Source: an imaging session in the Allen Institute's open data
# Between flashes, deep cells of visual cortex carry a trace of the last picture

A picture appears for a quarter of a second and the screen turns grey. In the primary visual cortex of this mouse, activity fell to its lowest point about 200 ms later. Then, with nothing on the screen, some neurons began to climb again, and which ones climbed depended on which picture had just gone. About a tenth did so after any given picture, and a third after at least one. These cells were scarce near the surface and formed the majority at the deepest levels imaged. They lay just beneath a narrow band of quite different cells that marked the arrival and departure of a picture within about 50 to 65 ms.

The mouse was still in training. She was supposed to report when the picture changed, but she answered slowly and had almost stopped by the end of the hour. The late activity continued undiminished. It looks more like an automatic after-effect of seeing than a memory held for the sake of a reward.

## The circuit and the experiment

Primary visual cortex receives the eye's signals through the thalamus, mainly in layer 4 and the lower part of layer 3. From there activity spreads up through layers 2 and 3 and down to layer 5. Layer 1, at the surface, holds only scattered inhibitory neurons.

In this 15-week-old female, excitatory and inhibitory neurons alike made the fast calcium indicator jGCaMP8s, in a form tethered within the cell body. The two classes cannot be told apart here. A two-photon microscope followed 2,658 cells in one column of cortex about 400 µm wide, at eight depths from 42 to 328 µm, 9.5 times per second. Activity is given as ΔF/F, the fractional increase in a cell's fluorescence.

One of eight natural pictures was flashed for 250 ms, with 500 ms of grey between flashes, and repeated until it was swapped for another. A lick 150 to 750 ms after the swap earned water. The hour held 4,799 flashes and 295 changes, 20 of which came with free water. This is the first training stage to use natural pictures, although the record does not say how many days she had spent on them. All measurements below come from this one session.

## A narrow band of cells responds first

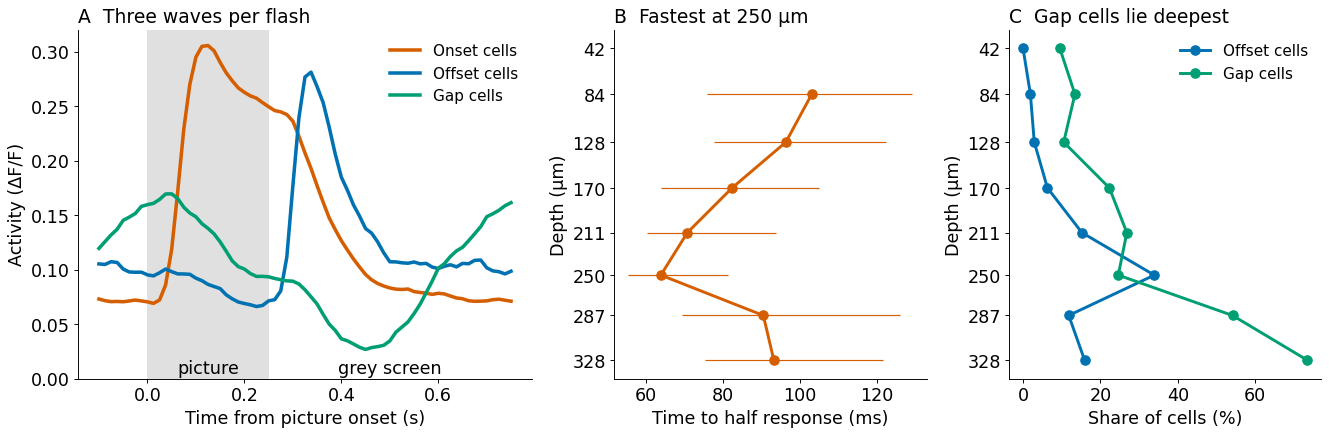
Each flash set off three waves: one at the picture's onset, one at its offset and one late in the grey gap (panel A shows each group of cells with the pictures that suit it). In all, 64% of cells were excited while at least one picture was on the screen, typically by two of the eight. The share rose from 20% at 84 µm to 83% at 328 µm.

The order of response followed depth closely (panel B shows medians and the middle half of cells). Among 1,089 strongly driven cells, those at 250 µm reached half of their response in a median of 64 ms. Going upward, the time lengthened to 71 ms at 211 µm, 82 ms at 170 µm and 96 ms at 128 µm. Going downward it jumped at once, to 91 ms at 287 µm. The 250 and 128 µm levels were imaged simultaneously, so their 32 ms difference cannot come from the scanning sequence. The pattern also held among cells with responses of similar size.

Cells kept their place in this order. Their ranks early and late in the session correlated at 0.85, and their ranks for two different pictures at 0.69.

The same band signalled the picture's disappearance. Offset cells, which jumped just after the screen turned grey, made up 34% of cells at 250 µm, against 3% at 128 µm and 12% at 287 µm (panel C). They reached half of their response 52 ms after the picture ended. Most of them, 78%, were also excited during some picture, usually a different one.

Direct thalamic drive is the probable explanation. A cell that sums light and dark signals from the thalamus should fire when a well-matched pattern appears, and also when a pattern of opposite contrast vanishes. The fast band would then be the input zone, and the slower cells beneath it might belong to the border with layer 5. That assignment is a guess from physiology, since 250 µm is shallow for layer 4 and the layers were not marked anatomically.

## A third of the cells climb during the grey, and they are selective

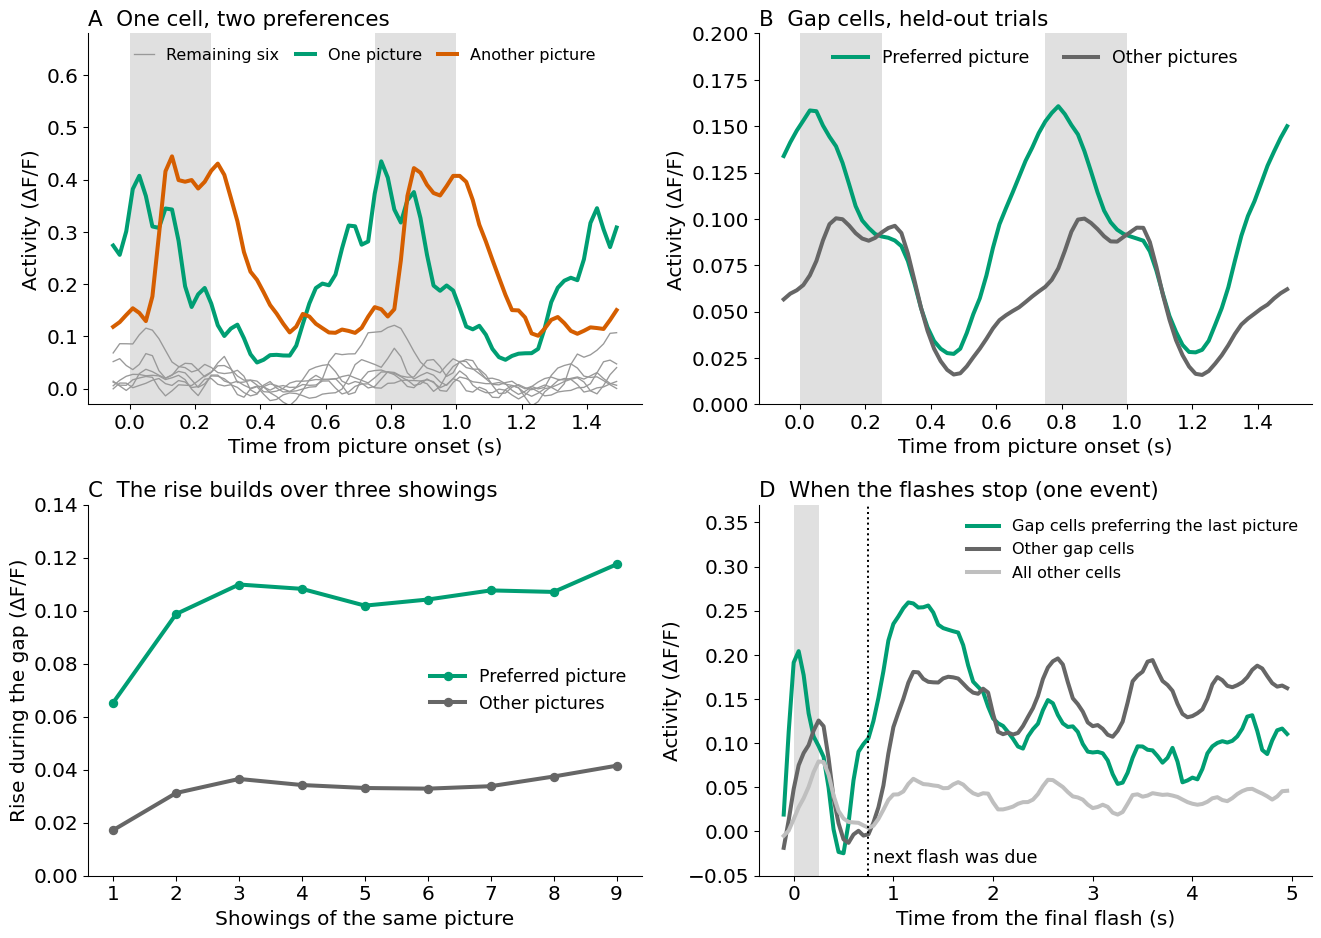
The third wave came from 875 cells, 33% of the total, here called gap cells. After at least one picture, their activity rose reliably by more than 0.05 between about 200 and 450 ms into the grey. With the flash times scrambled, at most one cell met that standard. Gap cells made up 11% of cells at 128 µm, 25% at 250 µm, 54% at 287 µm and 73% at 328 µm.

In 90% of them, the size of the rise depended on the picture. On trials not used to establish a cell's preference, the rise averaged 0.11 after its preferred picture and 0.04 after the others (panel B). Calcium left over from the flash can only fade, so the widening difference requires new activity. The two traces nearly meet in the trough largely because a preferred picture here means the one with the biggest rise. The picture that left a cell most active at the end of the gap already led the others by 0.08 in the trough, and its lead grew to 0.115. The late wave thus reinforced a trace that had never vanished.

The cells said a good deal about what had been shown. A subset of 187 gap cells had no detectable excitation during any picture or at its offset. Their activity at the end of a single gap still identified the preceding picture 74% of the time, where chance is 12.5%. They were informative throughout the cycle, scoring 80% during the picture and 65% in the trough, while the rise alone gave 51%.

Most gap cells, 76%, did also respond during some picture. The cell in panel A fires during one picture and climbs in the gaps after another. Across gap cells, the preference during the gap was unrelated or weakly opposite to the preference during a picture's first showing. The median correlation lay between −0.04 and about −0.2, depending on the allowance for leftover calcium. The late wave is therefore not a simple replay of the picture, though it could be partly a negative of it.

Movement did not produce the rise, which was slightly larger, 0.13, when the mouse neither licked nor moved the wheel. Stray light from surrounding tissue explains only a little. After a harsher allowance for it, 26% of all cells and 56% of the deepest still qualified.

Related activity is known. Brief gratings evoke a late, orientation-selective depolarisation in mouse visual cortex (Funayama and colleagues, 2015, PLoS Biology). In this task, electrode recordings show firing that ramps between pictures, with picture-suppressed cells commoner in deep layers (Nitzan and Buzsáki, 2025, Science Advances). VIP interneurons also ramp when familiar pictures are withheld (Garrett and colleagues, 2020, eLife). The gap cells here are far too numerous to be mainly VIP cells, and most are presumably excitatory.

## The climb looks like a rebound, and accounts for most suppression

The rise was already selective after a picture's first showing. It grew from 0.065 then to 0.11 by the third showing and levelled off (panel C above). It was 0.11 early in the session, while the mouse was working, and 0.11 in the last 20 minutes, when she was not.

The end of the session gave one chance to see the wave uninterrupted (panel D). The 196 gap cells that preferred the final picture kept climbing past the moment when the next flash was due. They peaked at 0.26 about 0.9 s after the picture ended, while other gap cells reached 0.18. Their advantage was gone about 2 s after the flash. Both groups then stayed more active on the blank screen than the remaining cells. This is a single event, but it suggests that each repeat normally cuts short a slower process.

That interruption is most of what passes for suppression here. Pictures reliably lowered activity in 283 cells, 11% of the total, ranging from 4% at 128 µm to 25% at 328 µm. In 74% of cases, the picture that suppressed a cell was one after which it climbed, an overlap partly built in because the drop is measured from the end of the gap. More tellingly, the drop averaged 0.10 on repeats but only 0.03 on that picture's first showing, before any climb had built up. Suppression was also selective, since 182 of the 283 cells were excited by another picture.

A plausible mechanism has two parts. A broad pause after each flash, from inhibition or lost drive, holds down cells that would otherwise be active on grey. As it lifts, adaptation left by the particular picture determines which cells overshoot. That adaptation could lie in cortex, thalamus or retina. A learned expectation of the next flash remains possible, because the rhythm never varied, but nothing observed requires one.

## A new picture doubles the response, and gap cells add to it

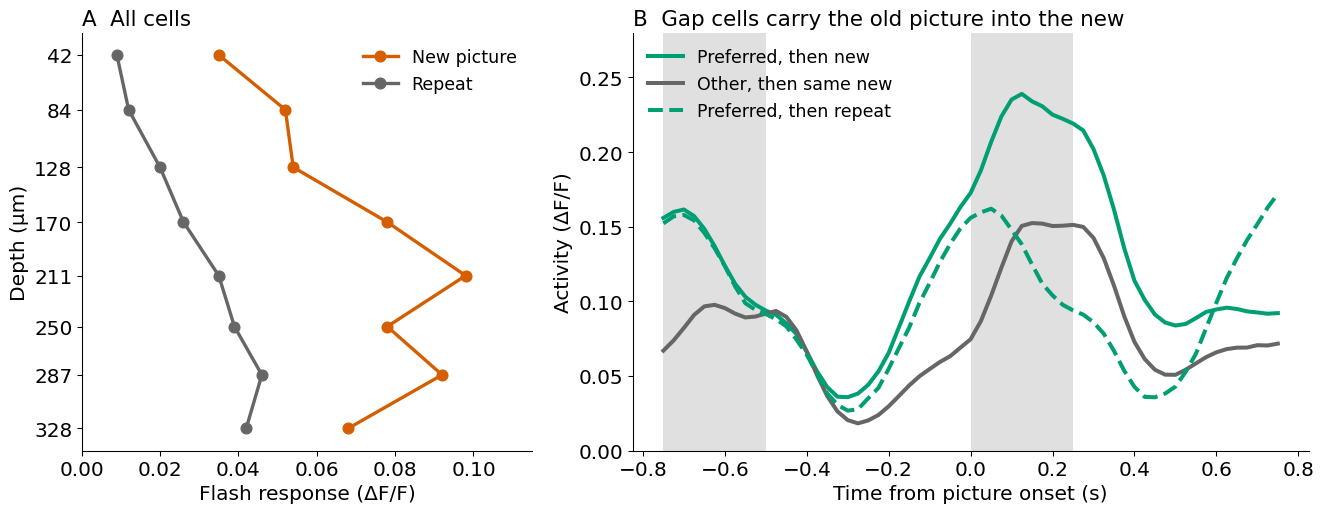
As is usual in this task, a new picture evoked more activity than a repeated one: 0.076 against 0.033, averaged over all cells. The response had fallen back to 0.033 by the second showing. Individually, 26% of cells responded reliably more to changes, and just one cell responded reliably less.

The contrast sharpened toward the surface (panel A). A change evoked 1.6 times the repeat response at 328 µm, 2.0 times at 250 µm and 4.4 times at 84 µm. Even the sparse layer 1 cells, which barely followed repeats, rose from 0.009 to 0.035, or to 0.024 when the mouse kept still. Upper cells lost more of their response with repetition, yet they still reported which picture was on the screen. Activity at 128 µm alone identified 99% of repeated pictures, as did activity at 328 µm. Depressing synapses can account for change responses in this task (Hu and colleagues, 2021, PLoS Computational Biology). Depression compounded over successive relays could give the upward gradient, though it would not explain why the ratio was lowest beneath the fast band.

Gap cells contributed in a different way (panel B). When their preferred picture was repeated, their activity turned downward and averaged 0.12 during the flash, partly because that picture tends to drive them weakly in any case. When a new picture came instead, it continued upward and averaged 0.23. The same new picture gave only 0.15 if it followed some other picture. The extra 0.08 roughly equals the head start the cells had gained in the gap, so the old picture's trace, some of it leftover calcium, seems simply to add to the new response.

This was a minor part of the whole change signal. Cells excited by the new picture supplied 47% of the extra activity at a change, and gap cells of the old picture supplied 13%. Small increases across the remaining cells made up the rest. The strength of these gap cells' activity just before a change did not detectably predict whether the mouse licked. The cortex holds an active trace of the last picture, but there is no evidence here that she used it.

## The cortex keeps detecting changes that the mouse ignores

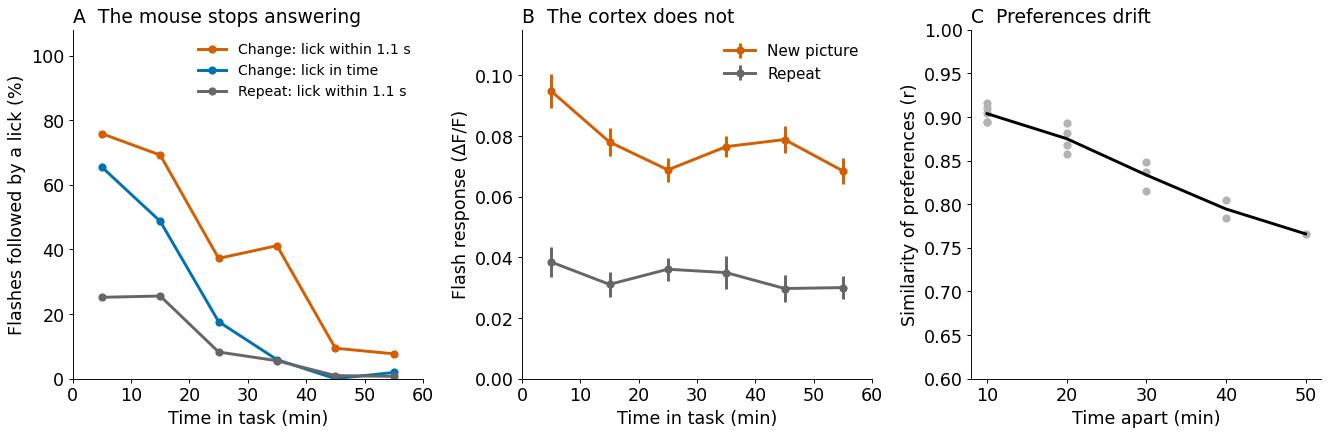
The mouse earned water on only 51 of 275 test changes. That understates what she saw, because on another 47 she licked just too late, between 0.75 and 1.1 s. In the first 20 minutes she licked within 1.1 s of 72% of changes, against 25% of repeats. In the last 20 minutes she did so for 9% of changes and earned one reward (panel A).

Over the same span, the cortical response to a change fell by only 15% (panel B). The loss was greatest near the surface. At 128 µm and above the response dropped from 0.068 to 0.047, while at the two deepest levels it went from 0.083 to 0.085. Upper cells may depend more on arousal, although the upper levels also dimmed more during the hour.

The population's activity during a single flash flagged all 98 changes that drew a lick. It also flagged 88% of the 177 that did not, while wrongly flagging 6% of the repeats before them. With picture and time in the session accounted for, the rise over the first 150 ms did not differ detectably between answered and ignored changes. Overall activity, however, was marginally higher just before answered changes, by about 0.01, and clearly led by 0.02 at around 220 ms, well before she licked. The lead remained when the wheel stayed still throughout the flash. It could reflect arousal, preparation to move or a slightly stronger sensory signal.

She also had strong biases. She answered 22 of 34 changes to one picture and 2 of 33 to another, though the two evoked similar mean responses, 0.081 and 0.075. Across all eight pictures, larger responses did tend to draw more licks (rank correlation 0.74), so sensory strength probably mattered somewhat. Most failures, however, seem to have arisen beyond this patch of cortex, in motivation or in the still unfinished link from seeing a change to acting on it.

## Preferences drift within the hour

Among 1,488 picture-driven cells, 62% had the same favourite picture in the first and last 20 minutes. Noise explains only part of the turnover, since 78% agreed when the same trials were divided into interleaved sets. About half of the cells that switched moved to their former second choice. The similarity of the population's preferences fell steadily with time, from 0.90 between neighbouring ten-minute periods to 0.77 between periods 50 minutes apart (panel C above). Gap preferences were noisier and also drifted, with 45% agreement across the hour against 56% for interleaved sets.

The drift cost the population almost nothing. Activity patterns from the first 20 minutes identified 99.5% of flashes in the last 20.

Agreement was no better in the cells whose resting brightness was steadiest (62%), or when the mouse was still (60%), and the focus shifted by only about 2 µm at most. That argues against slipping focus and movement as the main causes. Slow adaptation or plasticity could be responsible, but so could a gradual shift of gaze or pupil size, for which no measurements were available.

## Running fills the trough and leaves a lull

The mouse ran for only about 3% of the session, so these observations are tentative. During 150 flashes with the wheel turning briskly, the gap cells' rise shrank from 0.12 to 0.03. This was mainly because their trough filled in, from 0.015 at rest to 0.084, while their level at the end of the gap changed little. Responses to the pictures themselves were slightly larger. The pause and rebound thus belong chiefly to the stationary animal, and this mouse's stillness may be why they were so prominent. Running is known to depolarise visual cortical neurons, which could override the pause.

After she stopped, the whole column went dim. From 3 to 20 s after five sustained runs, mean activity was 0.014, against 0.047 at rest, and it took roughly 40 s to recover. The drop followed four of the five runs. The fifth began soon after the fourth, while activity was still low. The flash responses of picture-driven cells were nearly intact on top of the lowered baseline, at 0.125 against 0.133.

This may be a real lull in background firing. However, even the least active cells showed about half of the drop, and changes in blood volume are known to alter two-photon signals (Yogesh and colleagues, 2025, eLife). Part of the lull may therefore be the shadow of dilated vessels.

